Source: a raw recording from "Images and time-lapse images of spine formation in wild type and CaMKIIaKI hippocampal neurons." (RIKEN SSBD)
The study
The authors ask how the kinase activity of CaMKIIalpha and the small GTPase Rap1 relate to dendritic spines of mouse hippocampal neurons.

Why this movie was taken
It is one of three control sessions, set against three with the CaMKII inhibitor KN93. Dissociated neurons (16-21 days in vitro, 37 C) express the Rap1 activity FRET sensor Raichu-Rap1. KN92, the inactive analogue of KN93, was added 30 min before imaging (10 µM is inferred); no stimulus during the movie is recorded. Confocal frames show dendrites and spines. Colour is the background-subtracted YFP/CFP ratio in steps: dark blue (low ratio, low Rap1 activity), light blue, cyan, green, yellow, orange, red, magenta, white (high). This order is inferred; there is no colour bar, and the numeric range is unknown and may differ between movies. Black lies outside a CFP-threshold mask, so thin or dim processes may seem broken or vanish, and ratios at edges are noisy. 7 frames, 30 min apart according to the archive (0 to 3 h, unconfirmed; no printed clock). 0.0932 µm per pixel, field about 48 µm wide. Any projection or alignment is not recorded.

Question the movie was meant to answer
Under control treatment, what are the Rap1 activity signal and the shape of dendrites and spines over several hours, and does either change?

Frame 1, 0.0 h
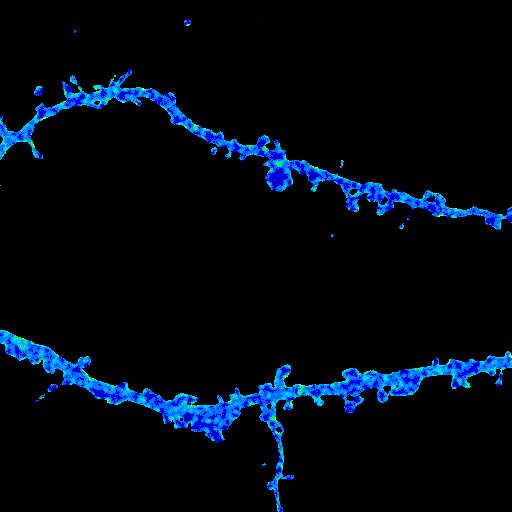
Two spiny stretches of hippocampal dendrite, one giving off a thin side process, are at a low Rap1 activity signal at the start of this control session. Each spine normally houses the receiving side of an excitatory synapse, with an actin-filled head joined to the shaft by a narrow neck. Calcium entering through NMDA receptors activates CaMKIIα there. In other work, CaMKII phosphorylates SynGAP, which switches off Ras and Rap, while active Rap1 has been linked to AMPA receptor removal and to thinner or smaller spines. Raichu-Rap1 reports the balance of Rap1 activators and GAPs: its Rap1 module, when GTP-loaded, binds its effector domain and raises FRET. KN92 should leave CaMKII catalysis intact, so the session asks how stable Rap1 and spines are without inhibition.

Sensor ratios sit in the lowest steps along both shafts and in most spines, with no clear spine-to-shaft difference; scattered higher values lie mostly at edges, where noise is expected. The dendrites carry stubby and headed protrusions and a few longer thin ones, and detached heads probably have necks too dim for the mask. A round, low-ratio body about 2.5 µm wide on the upper dendrite is too big for a typical spine, perhaps a swelling or clustered heads.

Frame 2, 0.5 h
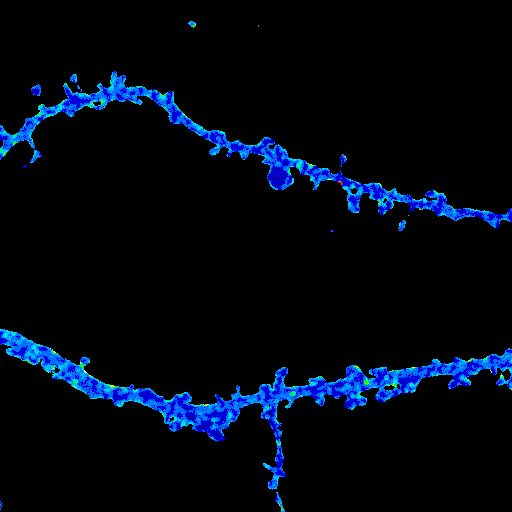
Rap1 activity stays low half an hour on, while individual spines change shape around a largely preserved layout. Both shafts and most spine heads remain in the lowest ratio steps, and the share of their interior in the two lowest steps rises from about 31% to 42%. This drop runs along the whole length of both dendrites at once, so it is not a local event at particular synapses; it could be a dendrite-wide easing of Rap1 activity or a small offset in the measured ratio. One step cannot be called a trend.

On the upper dendrite, a long slanting protrusion has given way to short, upright stubs, and a detached head further along looks larger. A low bump now stands on the lower dendrite where the shaft edge was smooth. Spine actin is known to turn over within minutes, so remodelling of this size needs no change in Rap1, although small focus shifts could also alter these outlines. The break in the thin side process is probably dim signal lost from the mask.

The large round body persists at a uniformly low ratio, which argues against a brief swelling.

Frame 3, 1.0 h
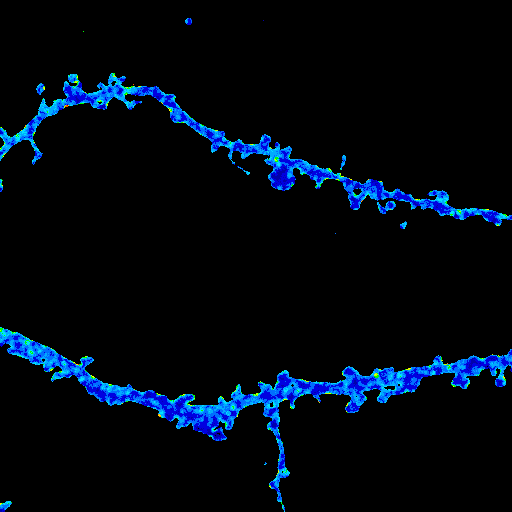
Spines keep remodelling while Rap1 activity stays at its low baseline, so without CaMKII inhibition the two are not visibly linked at this time scale. Both shafts and most heads remain in the lowest ratio steps, with slightly higher values mainly at edges and in thin parts.

The changes go in both directions. On the lower dendrite, a stub has flattened into the shaft and the one opposite has thinned to a point, while a spine farther along now shows a round head on a narrow neck. A fine, broken thread beneath the upper dendrite may be a new filopodium, an exploratory process that can precede a spine, although it may only have come into focus or above the mask.

The thin side process is continuous again, supporting signal dropout rather than breakage. The large round body persists at low ratio with a more scalloped edge, its identity still unclear.

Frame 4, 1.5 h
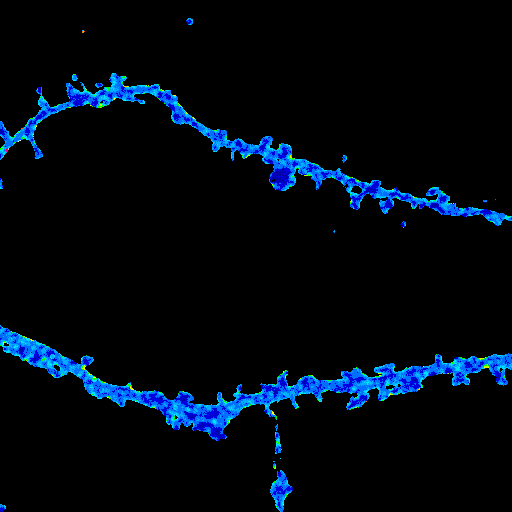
The thin side process thins near the dendrite and thickens farther out. Its stalk is reduced to fragments, while beyond them a swelling about 2 µm wide and 4 µm long, running to the limit of view, replaces a process that was about 0.5 µm wide between two small side bumps. Cytoplasm may have gathered in this distal stretch, which would weaken my earlier view that breaks here are only signal dropout; a process tilting, with its base leaving focus as its far part enters it, would look similar. The swelling stays at a low Rap1 ratio, so filling it needed no visible Rap1 activation.

Spines continue to remodel in both directions. On the lower dendrite, one rounded head has become pointed, a neighbouring stub beneath the shaft has lengthened, and a broad bump has appeared farther along. The possible filopodium under the upper dendrite is down to a short stub, which fits a brief exploratory process, or loss below the mask.

Both dendrites together show less of the two lowest ratio steps, back to the 31% seen at 0.0 h, so the drop at 0.5 h was a baseline fluctuation shared by the whole field. The large round body persists at the lowest values.

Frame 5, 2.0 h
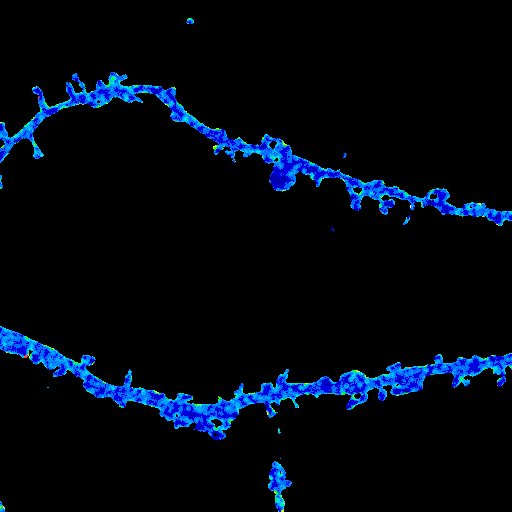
Spines extend, bend and change their heads while Rap1 activity stays at its low baseline, so remodelling still proceeds without a visible swing at single spines. On the lower dendrite, a small bump has grown into a slender protrusion about 1.5 µm long, probably pushed out by actin polymerisation. Farther along, a broad, uneven bump has rounded into a dome, with a smaller dome newly raised next to it and a small head now standing out on its own neck. On the upper dendrite, two hooked spines close into loops, by bending or by overlap in projection; the one toward the thin end was already closed at 0.0 h. Just beyond it, a broad bump about 2 µm across has risen from a slim stretch of shaft.

Near the bend of the upper dendrite, a second head has rejoined its neck, as at 1.0 h, and its neighbour keeps the neck visible at 1.5 h, supporting the idea that those necks had been too dim for the mask.

The side process's stalk has now almost vanished, leaving one faint dot. The swelling's edge lies almost 1 µm nearer the dendrite, with a constriction beyond it, while its side bumps keep their place. That fits thickening or a focus change in place better than one-way transport. Both dendrites again shift together toward the lowest steps, and the round body persists at low ratio.

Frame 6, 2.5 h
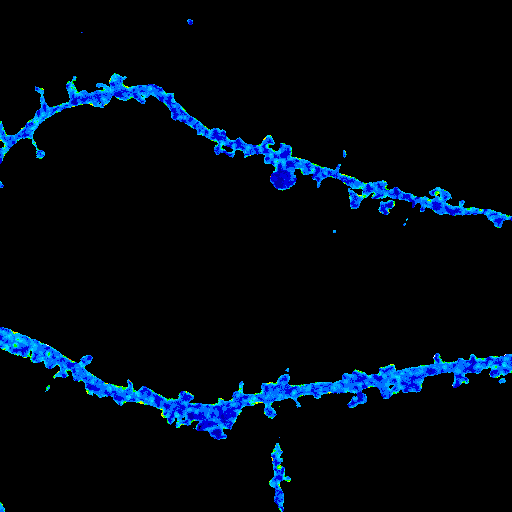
Spine growth at several sites proves short-lived, while Rap1 activity stays near its low baseline. On the lower dendrite, the slender protrusion seen at 2.0 h has shrunk to roughly half its length, the smaller dome has flattened into the shaft, and a separate small head has merged into the neighbouring cluster. The larger dome has become uneven in outline but keeps its height. Probably actin assembly that had pushed these membranes out has given way to disassembly, though a focus shift could flatten outlines too.

On the upper dendrite, one looped spine has opened into a broad cap on a short neck and the loop near the round body has reopened, so neither was a lasting fusion. Beyond the cap, the broad bump of 2.0 h has collapsed and a small stub stands beside its site. A long spine near the bend now has a small round head on a much finer neck.

The side process's swelling has spread into a longer, slimmer segment reaching nearly 2 µm closer to the dendrite, which fits reversible redistribution of cytoplasm or a changing focal plane better than one-way transport; its stalk is still missing. Both dendrites return together to the ratio mix of 0.0 and 1.5 h, within earlier fluctuations. The large round body is unchanged.

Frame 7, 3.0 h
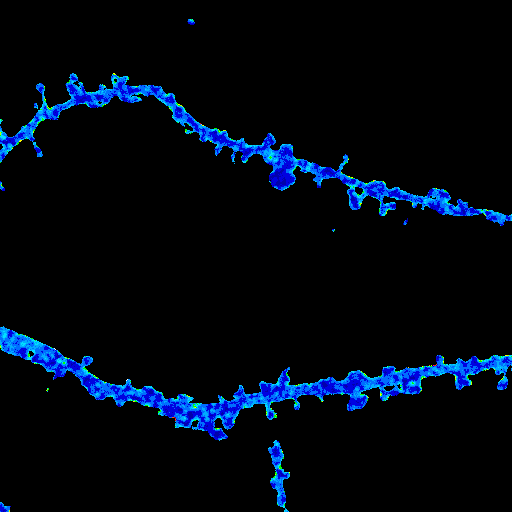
Spines regrow where they had just shrunk, and Rap1 activity ends the session at its low baseline. On the lower dendrite, the larger dome has regained a rounded outline, and a low swelling is back where the smaller one had flattened, so that loss was reversible, or partly a focus effect. The spine opposite the larger dome has a much broader head, and a small detached head at the far end has enlarged and gained a visible neck. Probably local actin assembly is outpacing disassembly in these spines.

Other spines go the opposite way: near the upper bend, the round head on its fine neck has become a narrow, tapered tip, while the cap-shaped spine has settled against the shaft.

The side process remains a separate segment, its stalk missing since 2.0 h. Its nearer end stays about where it was, and its two side bumps are still recognisable.

Both dendrites shift together toward the lowest steps, from about 31% to 45% of their interior, reversing the change at 2.5 h. Because every stretch moves at once, this points to a dendrite-wide or measurement-wide fluctuation, not to Rap1 switching at the spines that changed. Over 3 h, then, this control shows bidirectional spine remodelling around a stable layout, with no sustained Rap1 trend. The large round body persists, still unidentified.

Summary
Dendritic spines house excitatory synapses, and actin turnover continually reshapes them. Raichu-Rap1 reports the balance between Rap1's activators and its GAPs. In other work, CaMKII regulates one of those GAPs, SynGAP, and Rap has been linked to AMPA receptor removal (PMC10920261), and its activator Epac2 to spine shrinkage (PMC6639166). KN92 should leave CaMKII catalysis intact.

Over 3 h, both dendrites kept their course and most spine sites, and Rap1 activity stayed low. Meanwhile individual spines changed in both directions, as unstimulated spines do in similar cultures (PMC4237958). By 1.0 h some stubs had flattened, another spine had a clear head on a neck, and a possible filopodium appeared that was only a stub by 1.5 h. On the lower dendrite, a slender protrusion and a small dome stood out at 2.0 h and shrank by 2.5 h; the dome partly returned at 3.0 h. On the upper dendrite, two hooked spines closed into loops and a broad bump rose at 2.0 h, all changed again by 2.5 h. The side process thinned and swelled at 1.5 h, and its visible connection to the dendrite was missing from 2.0 h on. Local actin assembly and disassembly probably drove the spine changes, though focus and masking may have contributed.

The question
Rap1 activity shows no sustained change: shafts and most spine heads stay in the lowest ratio steps from 0.0 to 3.0 h. The share of dendrite interior in the two lowest steps swings between about 31% (0.0, 1.5, 2.5 h) and 40-45% (0.5, 1.0, 2.0, 3.0 h). At each swing nearly every stretch of both dendrites moves together, so these are dendrite-wide or measurement-wide fluctuations, not events at single spines. Dendrite layout is stable, while single spines remodel without a clear net gain or loss, best seen at 1.0, 2.0, 2.5 and 3.0 h.

The movie answers the question partly. Stepped ratios could hide small changes, 30 min gaps miss brief Rap1 pulses, and masking blurs spine growth with focus. The other two KN92 sessions drift in opposite directions, one toward higher and one toward lower ratios, so a flat baseline is not a general property of the control. One field without a KN93 session cannot show CaMKII's role, nor exclude an effect of KN92, since no pre-drug frame is available.

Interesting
1. The side process ends as a segment about 2 µm from a headed stub at its former base (2.5 and 3.0 h). Its side bumps keep their positions throughout, so it stayed in place. It could be retracting or fragmenting, or be a process whose base left focus. Confidence in real separation is low. A membrane marker, z-stacks and axon/dendrite markers would test this.

2. The large round body stays below both shafts in ratio in every frame, even compared with equally deep shaft interior, while patches of higher value sit near its base at 0.0, 1.0 and 3.0 h. Blank points within its lowest-ratio region (1.5, 2.0 and 3.0 h) may mean it falls below the display scale. It could be a giant spine or swelling with little Rap1 activation, or its bright signal could distort the ratio. Persistence is certain, identity is not. PSD-95 labelling, electron microscopy and a binding-dead sensor would help.

3. The thicker end of the lower dendrite shows slightly higher ratios than the rest in every frame, possibly a regional Rap1 difference. Elsewhere on this dendrite, deeper interior tends to read lower, so thickness alone does not easily explain it, but background could. Confidence is moderate in the difference and low in its cause. Raw-ratio profiles along the dendrite with a mutant sensor would test it.

